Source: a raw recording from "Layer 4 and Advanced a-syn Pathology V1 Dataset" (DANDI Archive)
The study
Alpha-synuclein preformed fibrils, which seed Lewy-like aggregates, were injected into mouse primary visual cortex (V1), and neuronal calcium was imaged there in vivo months later. Thy1-jRGECO1a mice cover the advanced stage (11-13 months). The files do not say which mice got fibrils and which were controls.

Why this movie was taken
It is one of many runs collected to follow V1 activity. It shows live mouse 1226, 13 months after injection, in a visual stimulation run (labelled DG, read as drifting gratings; stimulus times not stored). Two-photon imaging of jRGECO1a, a red calcium indicator in excitatory neurons that brightens when they fire; it does not label aggregates. Left: fluorescence, fixed contrast. Right: rise above each pixel's 30th percentile in this clip, 0% (black) to +20% (white); fine speckle is noise, embossed edges are tissue motion. The clip is 150 frames over 59.6 s, 0.4 s apart, from raw frames 135-734 of 1500 (10 Hz), 4 averaged per frame, rigidly aligned and smoothed in time and space, so brief events are blurred. Bleaching was not corrected. Scale not recorded; the view may be rotated or mirrored. The clip was not chosen for its content and may be uneventful.

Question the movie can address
Does fluorescence in this field change during the run, and if so where, when, and is it neuronal activity, motion or noise?

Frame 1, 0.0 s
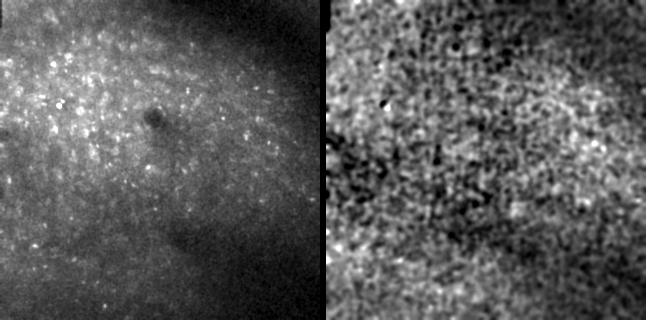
Excitatory neurons of V1 carry jRGECO1a here, and as they spike, calcium entering through voltage-gated channels binds the indicator and brightens it; in other work the signal rises within tens of milliseconds and decays over several hundred. In healthy V1, drifting gratings drive scattered orientation-tuned cells, while locomotion and arousal shift whole populations. The run can show whether neurons in this 13-month animal still produce such responses, although its fibril status is unknown and aggregates are unlabelled.

The tissue shows a diffuse glow, probably neuropil packed with dendrites and axons, studded with small bright puncta. Few cell bodies are distinct. Puncta that stay bright throughout would suggest indicator held in lysosomes, known for jRGECO1a, or age-related lipofuscin rather than firing. The dark round gap near the centre and the dark bands at the margins are probably blood vessels or their shadows.

At this moment no neuron is convincingly active. The fluorescence-rise map is mostly speckle, and its strongest feature, a paired dark and bright spot at one bright punctum, is what a slight tissue displacement produces. Broad, weak elevation toward one side and the lower field could be neuropil activity, but unbleached indicator at the start or a small focus shift would look similar.

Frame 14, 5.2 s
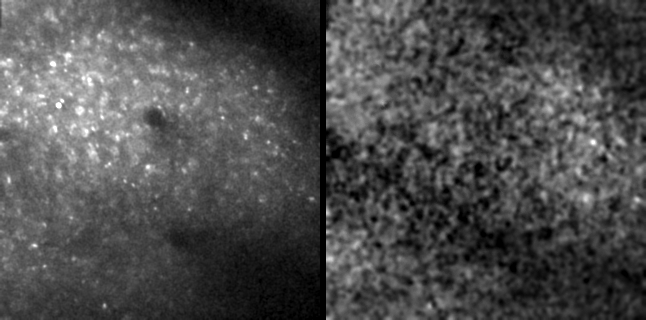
The V1 neurons give no convincing calcium response over these five seconds; no cell body or process brightens and then decays as a firing cell should. The bright puncta keep their places and nearly constant brightness, which modestly favours stored indicator or lipofuscin over spiking.

The main event is a brief brightening of the whole field: diffuse light rises by about 2% from 2.0 to 3.2 s and is back down by 4.4 s. Neuropil calcium can swell and fade together across V1 like this, but the brain is displaced at the same moment, so movement, or arousal together with movement, is just as likely. Beneath this pulse, diffuse light declines slowly everywhere, including the elevated flank and the lower field. A fall shared by all regions suggests bleaching or slow focus drift more than a local plateau of neuropil firing.

The paired dark and bright spot weakens by 1.6 s, is strong again from about 2.8 to 4.4 s, and is nearly gone at 5.2 s. This supports small back-and-forth brain movement, perhaps from breathing or posture. Without stimulus times, the quiet cannot be read as failed visual drive or as pathology.

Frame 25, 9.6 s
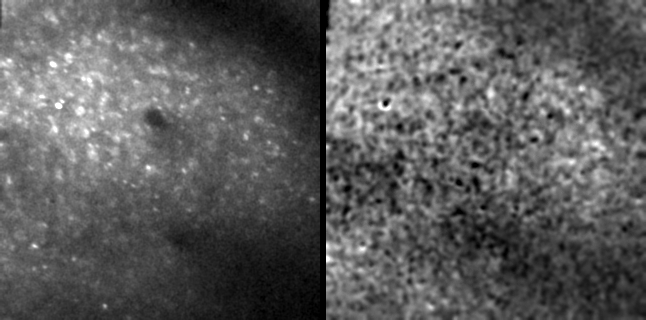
The tissue slips out of focus from about 7.5 s, probably because the mouse shifts posture or starts to walk, though its behaviour was not recorded. Many puncta soften and dim together, most strongly at 8.8-9.2 s, and at 8.4-9.6 s the brightest one becomes a dark centre with a bright rim in the rise map. Light spreading out of a sharp object this way points to tissue slipping in depth or smearing within the averaged frames; neurons falling silent would not form such rims. The sideways displacement is no larger than at 3 s, which also favours depth or fast jitter over a bigger slide.

Diffuse light brightens too, first in the upper tissue at 8.4-9.2 s and then across the field by 9.6 s, including the brightest tissue. In other work, locomotion and arousal raise V1 neuropil calcium, so real activity could accompany the movement, but a depth shift could produce the same diffuse rise. A few puncta on the opposite flank brighten from about 8 s and are still raised at 9.6 s, only less distinct against brighter surroundings; with motion this strong, I would not call them firing neurons.

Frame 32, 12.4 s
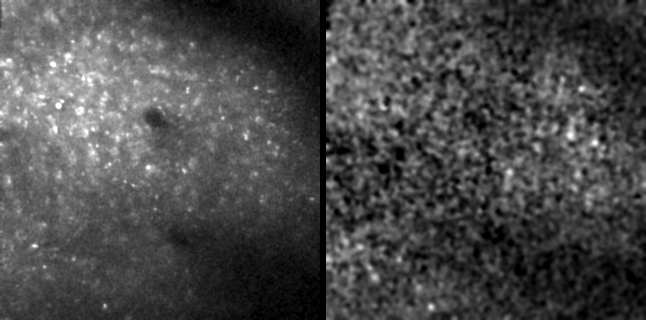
The brain settles back toward its earlier position, and no V1 neuron yet gives a clear calcium transient. The bright rim around the brightest punctum shrinks at 10.0-10.4 s and is gone by 11.2 s, while puncta across the field sharpen again. This recovery supports the earlier reading of tissue slipping in depth or smearing, although a small offset returns at this punctum by 12.4 s.

The diffuse elevation over the brightest tissue fades over the same 2-3 s. Its decline alongside refocusing favours displacement, but neuropil calcium falling as arousal subsides would look similar.

On the opposite flank, the puncta that brightened during the blur stay raised for the whole interval and stand out more plainly from about 11.6 s, as the tissue around them dims. Another in the lower field also stays raised throughout. They could be active dendrites or axons, but such plateaus would need repeated firing, and these spots are already bright in the tissue, so a new focal depth is probably the simpler cause.

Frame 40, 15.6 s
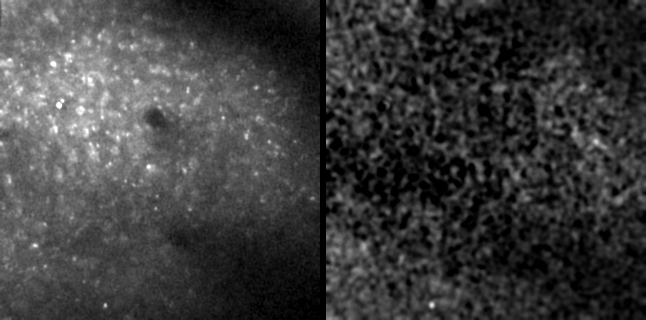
V1 returns to a quieter, dimmer state, and still no cell body fires a clear calcium transient. The diffuse elevation drops between 12.8 and 13.6 s, recovers slightly over the brightest tissue by 14.4-14.8 s, then sinks again by 15.6 s. Bleaching alone would not reverse like this. Neuropil calcium easing as arousal falls is possible, but small depth changes would probably do the same.

The puncta on the opposite flank mostly fade by 13.6 s, leaving only weaker elevation there, so their plateau was temporary. The lower-field punctum that I described as staying raised weakens at 14.0-14.4 s without vanishing, and is bright again by 15.2-15.6 s. The displacement mark at the brightest punctum at first follows a similar course: strong at 12.8 s, faint at 14.0 s, partly back at 15.2 s. But it fades again by 15.6 s while the lower punctum keeps brightening. Sideways position therefore explains this punctum only partly; a depth change, or activity in a process there, remains possible.

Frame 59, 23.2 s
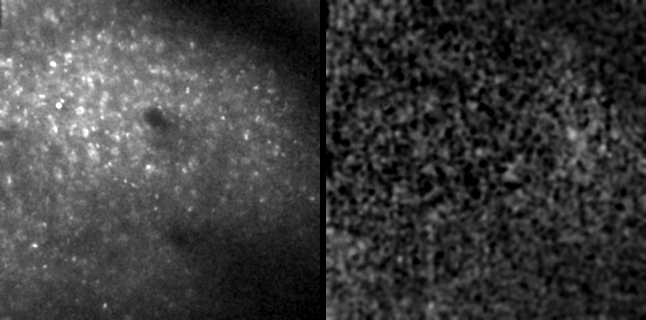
V1 stays quiet, and its only abrupt change is another small brain shift. Around 16 s the tissue slides back past its earlier position, and by 16.8 s it is in its sharpest focus so far. The brightest punctum then shows a strong paired bright and dark mark, and several other puncta brighten across the field, as stored indicator or pigment would when brought into focus. The sideways offset is mostly gone by 18.0 s, but the rest of the shift relaxes only slowly over the following seconds; no cell body shows a convincing calcium transient.

The lower-field punctum stays raised through 18.0 s, when two neighbours also brighten, falls by 19 s, recovers slightly near 21 s and is weak by 23 s. This slow course outlasts the displacement mark and resembles gradual depth drift, though repeated firing in a process is possible.

A weak, broad elevation on the opposite flank also lasts to 23.2 s, while the rest of the field becomes more even. Local neuropil activity could sustain it, but so could a slight tilt of the tissue; its slow course and lack of cellular outlines do not separate these.

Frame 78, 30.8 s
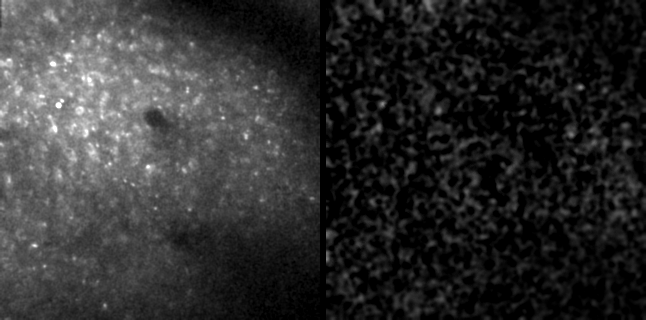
Neuropil, or a cell at the field's upper edge, now gives the best candidate so far for real V1 activity. From about 24.8 s a diffuse rise of a few percent covers the upper tissue beside the dark marginal band, peaks at 25.2-25.6 s, and has mostly faded by 27.2 s, leaving a compact bright spot cut off by the edge. The spot stands about 13-14% above its neighbours at 26.4-26.8 and again at 28.4 s. It is still about 9% up at 30.8 s, although it looks faint by then because the whole field has dimmed.

The tissue is displaced at 26.4-27.2 s but nearly back in place at 28.4 s, when the edge spot is strongest, so sideways motion alone explains it poorly; no other place along that border changes in the same way. Repeated firing in a soma or dendrite could sustain it for over five seconds, but a local depth change remains possible, and its full shape lies outside the view. A lower-field punctum that brightens at 27.2 s alongside the displacement mark is probably motion.

Elsewhere V1 quiets: the opposite-flank elevation lasts to about 27-28 s, then weakens. The overall decline could reflect lower neuropil calcium, bleaching or focus drift.

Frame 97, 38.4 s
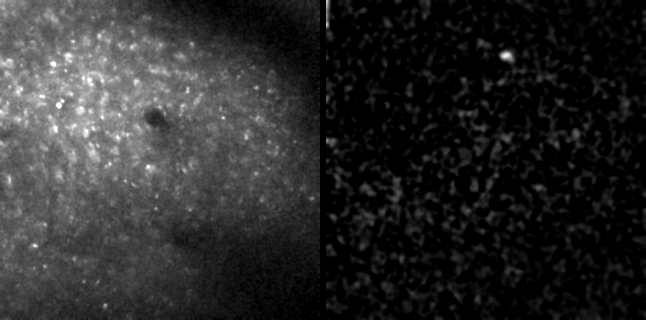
A small neuron or neuronal process in the upper tissue, near the dark marginal band, now gives the clearest sign of real activity so far. It is at baseline at 30.8 s, rises from 31.6 s, reaches about a third above its surroundings at 33.6 s, sinks to about 10% by 37.2-37.6 s, then brightens again at 38.4 s. It stays compact and in one place, without a dark partner. Because jRGECO1a in V1 loses half its signal within about 0.1-0.4 s of a response [PMC4846379, PMC6181368], the slow fall and rebound probably mean repeated, tapering spike bursts admitting calcium. A local depth shift is less likely but not excluded, and a soma cannot be told from a dendrite.

A second, weaker transient appears below the brightest tissue. A compact spot emerges at 35.6 s, trails a thin curved streak at 36.0-36.4 s, peaks at about 10-15% near 36.8 s and has largely gone by 38.4 s. It exceeds the local noise and comes while the tissue is nearly still, so a small soma or dendrite with an attached process probably fired briefly.

The spot at the upper edge persists, still 7-10% above its neighbours, until about 37 s. The surrounding neuropil rises diffusely at 32.0 s and falls by 34.4 s, which brief arousal or movement could explain.

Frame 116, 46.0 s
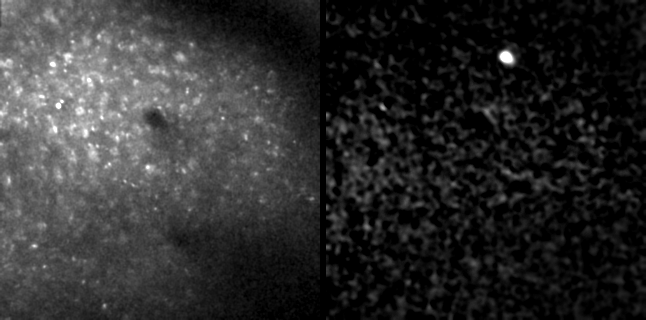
The neuron in the upper tissue probably fires repeatedly and more strongly, keeping its calcium raised for over seven seconds. Its signal rises to about 24% above its surroundings at 39.2 s, sags to 16% at 41.2 s, then climbs from 41.6 s to about 44% at 43.6-44.0 s and is easing by 46.0 s; the rise map saturates, but the fluorescence itself does not. It now stands out as a compact body larger than most puncta, which favours a soma over a thin process. jRGECO1a would have decayed without continued calcium entry. Impaired clearance could prolong the signal, but the sag and regrowth point to renewed bursts, and in another fibril-seeded mouse cortex transient kinetics were unaltered [PMC8643497].

The tissue softens slightly at 42.0-42.4 s. Blur would dim a small body, so it does not explain this cell's climb, and the plateau stays confined to one cell while the displacement mark at the brightest punctum comes and goes.

Diffuse light brightens by about 2%, in the upper tissue at 43.2-44.0 s and then progressively lower until about 46 s, by which time the upper tissue is quiet. A spreading change in neuropil activity is possible, but a tilt or focus change sweeping across the field could look the same. An oblique streak beside the vessel-like gap at 46.0 s is probably motion.

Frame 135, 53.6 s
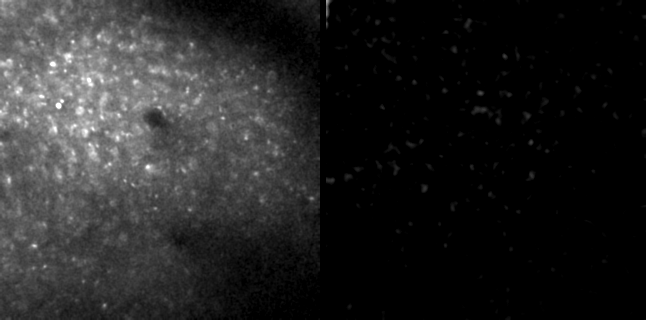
The neuron in the upper tissue winds down its sustained firing, and its calcium falls almost to baseline. Its signal drops steadily from about 37% above its surroundings at 46.0 s to 23% at 47.2 s, 12% at 48.4 s and about 5% from 49.2 s on, where it stays a little above its earlier resting level. A fall of roughly three seconds is much slower than jRGECO1a's own decay, so spiking probably tapered off instead of stopping at once. The field softens slightly at 46.4-47.6 s, but neighbouring puncta are sharp again by 48.8 s while this cell goes on fading, so a depth shift is a poorer explanation for it.

Diffuse light follows a separate course: a weak rise crosses the upper tissue at 48.0-48.8 s, just as the cell fades, and the spot at the upper edge brightens again by several percent until about 51.6 s, which could be renewed activity there. Most of the field then drops to or below its 30th-percentile level by 52.4-53.6 s. The puncta lose contrast at the same time, and stored indicator or pigment should not follow spiking, so a small focus change probably contributes, along with bleaching; falling neuropil calcium remains possible. No other neuron becomes convincingly active.

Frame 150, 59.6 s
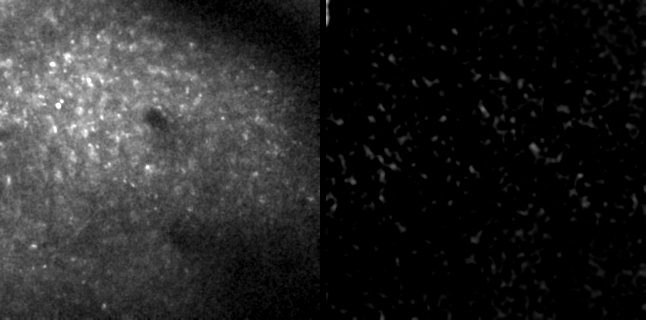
V1 ends the clip in its quiet state, and no neuron gives a convincing calcium transient. The cell in the upper tissue does not resume its sustained firing. It stays some 4-9% brighter against its surroundings than before its first burst, fluctuating without a clear build-up or decay; occasional spikes, slowly clearing calcium or a slightly changed focus could all leave such a residue. A weak, scattered rise at 54.4 s is largely gone by 55.6 s, too brief and patchy to call neuropil activity.

A faint spot keeps appearing at the edge of the vessel-like gap. Baseline fluorescence is low there, and the tissue sits slightly displaced from about 55 s to the end, so this shift or a change in vessel width could produce it without any spiking.

At 59.6 s speckle increases everywhere, including the dark margins, so this is probably noise, perhaps from weaker time-smoothing at the clip's end, rather than population firing.

Over the minute, one cell is the strongest candidate for real activity and one briefer, weaker transient is the next, while many broader changes are confounded by motion. Neither visual tuning nor an alpha-synuclein effect can be judged from this.

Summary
Excitatory V1 neurons admit calcium when they spike, which brightens jRGECO1a; the signal fades as calcium is cleared. Over this minute most of the field shows no convincing cellular response, and its many bright puncta largely keep their places and brightness. Diffuse light pulses by about 2% near 3 s while the brain is displaced. From about 7.5 to 10 s the tissue slips out of focus, puncta blur and the diffuse signal rises, then both recover by about 11-13 s. Another shift follows at 16-17 s. A spot at the upper edge brightens from about 25 s, peaks at 26.4-28.4 s, fades only by about 38-40 s and returns weakly at 48.4-51.6 s; it is ambiguous. In the upper tissue, one compact cell, probably a soma, fires in three waves: about 33% above its surroundings at 33.6 s, 24% at 39.2 s and 44% at 43.6-44.0 s. It falls from 46.0 to 49.2 s, probably because spiking tapered off, and keeps a residue of about 5%. A second small spot, briefly trailing a process, brightens by 10-15% at 35.6-38 s. Diffuse light falls unevenly by about 12% over the minute, more than the puncta do; bleaching, focus drift and falling neuropil calcium could all contribute.

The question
Partly answered. Fluorescence does change, and one cell near the dark upper margin gives the best evidence of neuronal activity: 31.6-49 s, clearest at 43.6-44.0 s. It is compact, rises and falls repeatedly, and keeps fading after neighbouring puncta have sharpened, so motion or noise explains it poorly. The brief spot below the brightest tissue (35.6-38 s, peak 36.8 s) also exceeds noise while the tissue is still. Paired or rimmed marks at the brightest punctum (0.0, 2.8-4.4, 8.0-9.6, 16.8 s) are motion. Speckle at 59.6 s is probably noise. Broad changes, including the elevation on one flank at 0.0-28 s, remain unresolved between neuropil activity, depth shift and bleaching. Visual drive and any alpha-synuclein effect cannot be judged.

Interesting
1. One neuron stays active for about 17 seconds while its surroundings are mostly quiet. It could be a sharply tuned cell under visual drive, spontaneous bursting or hyperexcitability. I am fairly confident of the activity, not its cause. Single cells raised for six to nine seconds also occur in another run of this mouse and in a second mouse, so it is not peculiar to this clip; a run of this mouse a month earlier, perhaps in another plane, shows dozens of active sites, many brief. Aligning it with stimulus times and checking repeats would test tuning; comparison with known fibril and control mice would test pathology.

2. Many puncta stay bright without calcium-like decay. They could be lysosomal indicator, known in Thy1-jRGECO1a mice [PMC6181368], or lipofuscin; confidence is moderate. Emission spectra, unlabelled age-matched mice and lysosomal staining could separate these, and phospho-synuclein staining could test any overlap with aggregates.

3. Diffuse light sometimes changes in one region first: it rises in the upper tissue at 25 s and 48 s, and sweeps from upper to lower tissue at 43-46 s. Neuropil could follow arousal independently of the active cell; confidence is low. Pupil and running records, with a calcium-insensitive second fluorophore to track depth and bleaching, would test this.

